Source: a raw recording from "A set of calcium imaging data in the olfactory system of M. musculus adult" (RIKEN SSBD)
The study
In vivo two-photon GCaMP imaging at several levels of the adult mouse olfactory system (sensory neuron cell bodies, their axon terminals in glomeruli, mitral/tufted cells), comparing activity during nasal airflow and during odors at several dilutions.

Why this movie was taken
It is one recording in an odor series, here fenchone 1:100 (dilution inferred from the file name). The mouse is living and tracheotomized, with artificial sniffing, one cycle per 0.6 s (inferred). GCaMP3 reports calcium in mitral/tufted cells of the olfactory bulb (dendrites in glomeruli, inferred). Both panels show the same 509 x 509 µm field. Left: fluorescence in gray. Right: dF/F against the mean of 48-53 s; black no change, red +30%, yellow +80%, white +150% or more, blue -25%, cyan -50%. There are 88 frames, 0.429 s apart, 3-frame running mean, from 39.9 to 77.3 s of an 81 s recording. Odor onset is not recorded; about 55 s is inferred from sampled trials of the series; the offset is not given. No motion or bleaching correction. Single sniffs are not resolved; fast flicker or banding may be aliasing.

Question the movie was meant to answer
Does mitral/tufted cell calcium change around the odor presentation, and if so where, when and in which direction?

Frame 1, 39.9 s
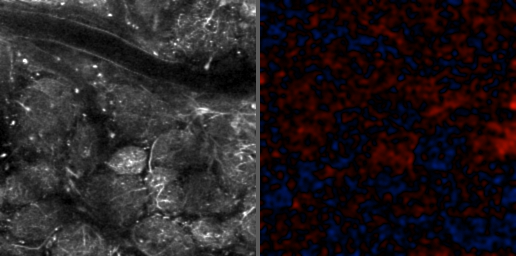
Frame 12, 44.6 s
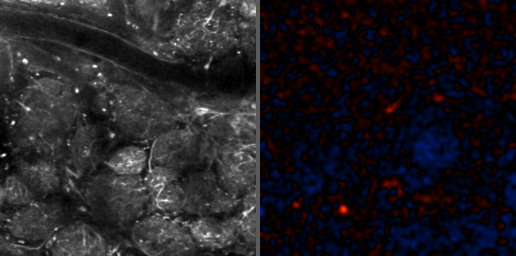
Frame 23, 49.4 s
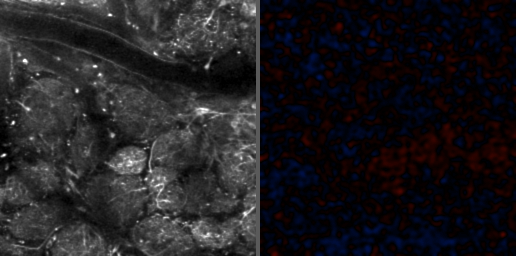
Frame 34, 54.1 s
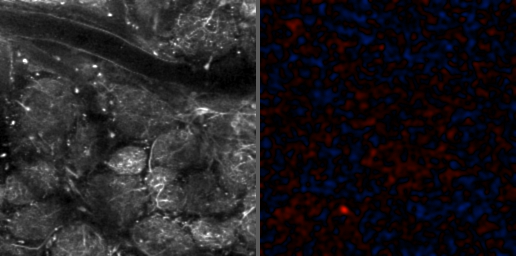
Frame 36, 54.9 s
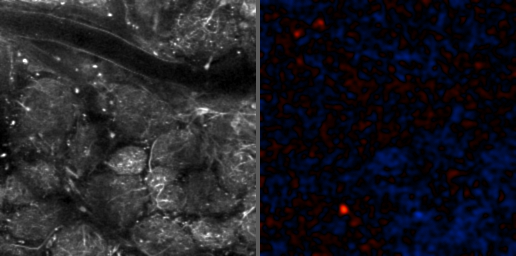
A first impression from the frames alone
Post-odor undershoot may follow pre-odor airflow coupling rather than odor excitation. Seen: before odor, the compact, edge, small and lower-margin glomeruli swing together on a roughly 1.5 s beat, while the large one below the compact glomerulus barely joins. After offset the coupled ones fall below reference (compact and small about -25 to -30%, lower pair about -25 to -35%, edge about -12%). The large one, among the strongest odor responders at above +100%, shows no comparable undershoot. Inference: a tuft can fall below baseline only if it has ongoing drive to lose, so undershoot may reveal hidden airflow-driven tone, transiently removed by adaptation or presynaptic inhibition. This links the airflow and odor halves of the study. A partial counterexample is a less sniff-bound glomerulus toward the opposite side, which dips to about -11 to -13%.

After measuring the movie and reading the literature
Airflow-coupled glomeruli dip deepest after an odor
In one patch of one mouse's olfactory bulb, the odor-excited glomeruli that had pulsed most with odor-free airflow fell furthest below their resting level when the odor stopped, however strongly the odor had excited them; why they fall is untested.

When fenchone ends, some glomeruli sink well below their resting fluorescence and others simply return to it. The first reader proposed that what separates them is not how strongly the odor excited them but how strongly they were already driven by air moving in the nose. The pattern is there, in one field of one animal with one odor. The cause is untested: no recording without airflow is available.

Before odor, the field carries a beat at 0.67 Hz, where a 0.6 s sniff would fold at this frame rate. Of 13 odor-excited glomeruli, all 8 with a clear beat dip by 8-40% in all three trials, and all 5 with a weak beat dip by 2-8%. The large glomerulus, which rises about 130%, falls only 2-3%. Beat size predicts depth (rho 0.84-0.87); peak response does not (0.07). The relation crosses trials and exceeds shifted-map controls. Averaging cannot create dips far below any pre-odor value.

Three results limit this. Bright glomeruli also beat and dip more; with peak and brightness controlled the relation falls to 0.58 (p=0.036) and to 0.35 when one glomerulus is dropped. The seven excited glomeruli outside the reader's list point the same way without significance (0.64, p=0.12). One glomerulus with almost no beat still dips 5-8% (all).

One glomerulus offers a useful contrast. It beats strongly but is suppressed rather than excited by fenchone; it does not dip, and its beat continues. Air was therefore still moving, and coupling alone is not enough. A local after-effect of excitation, such as adaptation of the glomerulus's own input, is the natural inference, resting on a single glomerulus.

Whether the tone removed is airflow drive itself is the weakest link. The beat should then shrink during the dip. It clearly does in the lower-left-margin glomerulus (0.12-0.36 of its former size) and lower right one (0.42-0.75), is ambiguous in lower left and compact, and does not shrink in small. The beat may only mark general resting activity.

The nearest paper opened, PMC13066794, reports suppressed OFF responses in mouse glomeruli but, in the passages read, no link to sniff coupling. PMC13116878 describes an airflow-dependent resting map that permits decreases, and PMC8059884 suppression as loss of ongoing excitation. What is left as new is the ranking of dip depth by pre-odor beat. The probable source (Iwata et al. 2017) could not be read and may show the dips. A no-airflow recording and unaveraged fast scans would decide the mechanism.

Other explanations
1. Odor excitation alone sets depth. Against: peak vs depth rho 0.07; the strongest responder dips 2-3%; adaptation fraction vs depth -0.05 in tiles. About 3%.

2. Brightness or detector-offset dilution. For: brightness vs depth 0.76-0.81 and vs beat 0.86. Against: brightness given beat and peak 0.11-0.23 (p=0.25), beat given peak and brightness 0.56-0.58 (p=0.036, down to 0.35 with one glomerulus left out); the dim large glomerulus rises about +130%, so it is not compressed. Brightness may also report resting calcium. About 20% as a major part.

3. General resting activity, not airflow-driven (spontaneous sensory firing, external tufted bursting), sets the room to fall; the beat only marks it. For: beat persists in small and often in compact; one glomerulus with no beat dips 5-8%. About 35%; it overlaps the main account, which says only resting drive.

4. Fall in nasal flow at offset. Against: the coupled, unexcited glomerulus neither dips nor loses its beat (n=1). About 3%.

5. Offset-evoked lateral inhibition or a general inverted OFF pattern. Against a field-wide version: sparing of that glomerulus and near-sparing of the strongest responder. About 15%.

6. Motion, focus, bleaching, averaging, display. Against: shift <=0.35 px, neighbours of opposite sign, three repeats, dips far below any pre-odor minimum in the four deepest. About 2%.

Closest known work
Nearest: PMC13066794 (passages opened): mouse mitral/tufted glomeruli and locust neurons; ON and OFF responses anticorrelated, with suppression after offset, attributed to intrinsic adaptation and inhibitory circuits. Same: post-odor suppression in glomerular dendrites. Differs: no relation to pre-odor sniff coupling in passages read. LEFT AS NEW: within one field, dip depth ranks with the pre-odor beat and not with excitation.

PMC13116878 (passages opened): glomerulus-specific resting map in awake mice, partly airflow-driven, said to permit graded decreases. Same: resting tone gives room to fall. Differs: no post-odor dip versus coupling in passages read.

PMC8059884 (passages opened): mitral/tufted suppression often accompanies a fall in ongoing glutamate. Same: suppression as loss of drive. Differs: not ranked by sniff coupling.

PMC7378796 (passages opened): sniff-locking of sensory and projection neurons. No post-odor test in passages read.

PMC4585128 (passages opened): glomerular habituation is peripheral; supports adaptation. No undershoot in passages read.

PMC6397952, PMC3610170, PMC6597857, PMC4672005: abstract openings only.

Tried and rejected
Not possible here: no-airflow floor, other odors or animals, sensory-axon movies; a trial opened by guessed name was refused.

Came out against or gave no support: 7 glomeruli outside the named ones, p=0.12; one beat-free glomerulus dips 5-8%; beat retained in small; scan-row phase test of aliasing, slope -0.19 cycle per 256 rows, r=-0.27, p=0.35, so aliasing rests on the frequency match alone; level after 72 s unrelated to the beat.

Neighbouring frequencies: fluctuation at 0.2-0.5 Hz predicts depth poorly (0.02-0.26), but 0.85 and 1.0 Hz give 0.46 and 0.45, and these amplitudes themselves correlate with the beat at 0.51-0.55.

Script failures: a check stopped on an empty percentile (redone as), a check on syntax (redone as), end of a check on formatting (redone as). Cubic fits around the dip may absorb its curve, so a two-exponential fit with simulated beats and a trial-difference check were added; the first could not separate beat from no beat tightly in the large glomerulus (simulated full beat 0.85 +/- 0.19). Tile p-values are not used because tiles are spatially correlated.

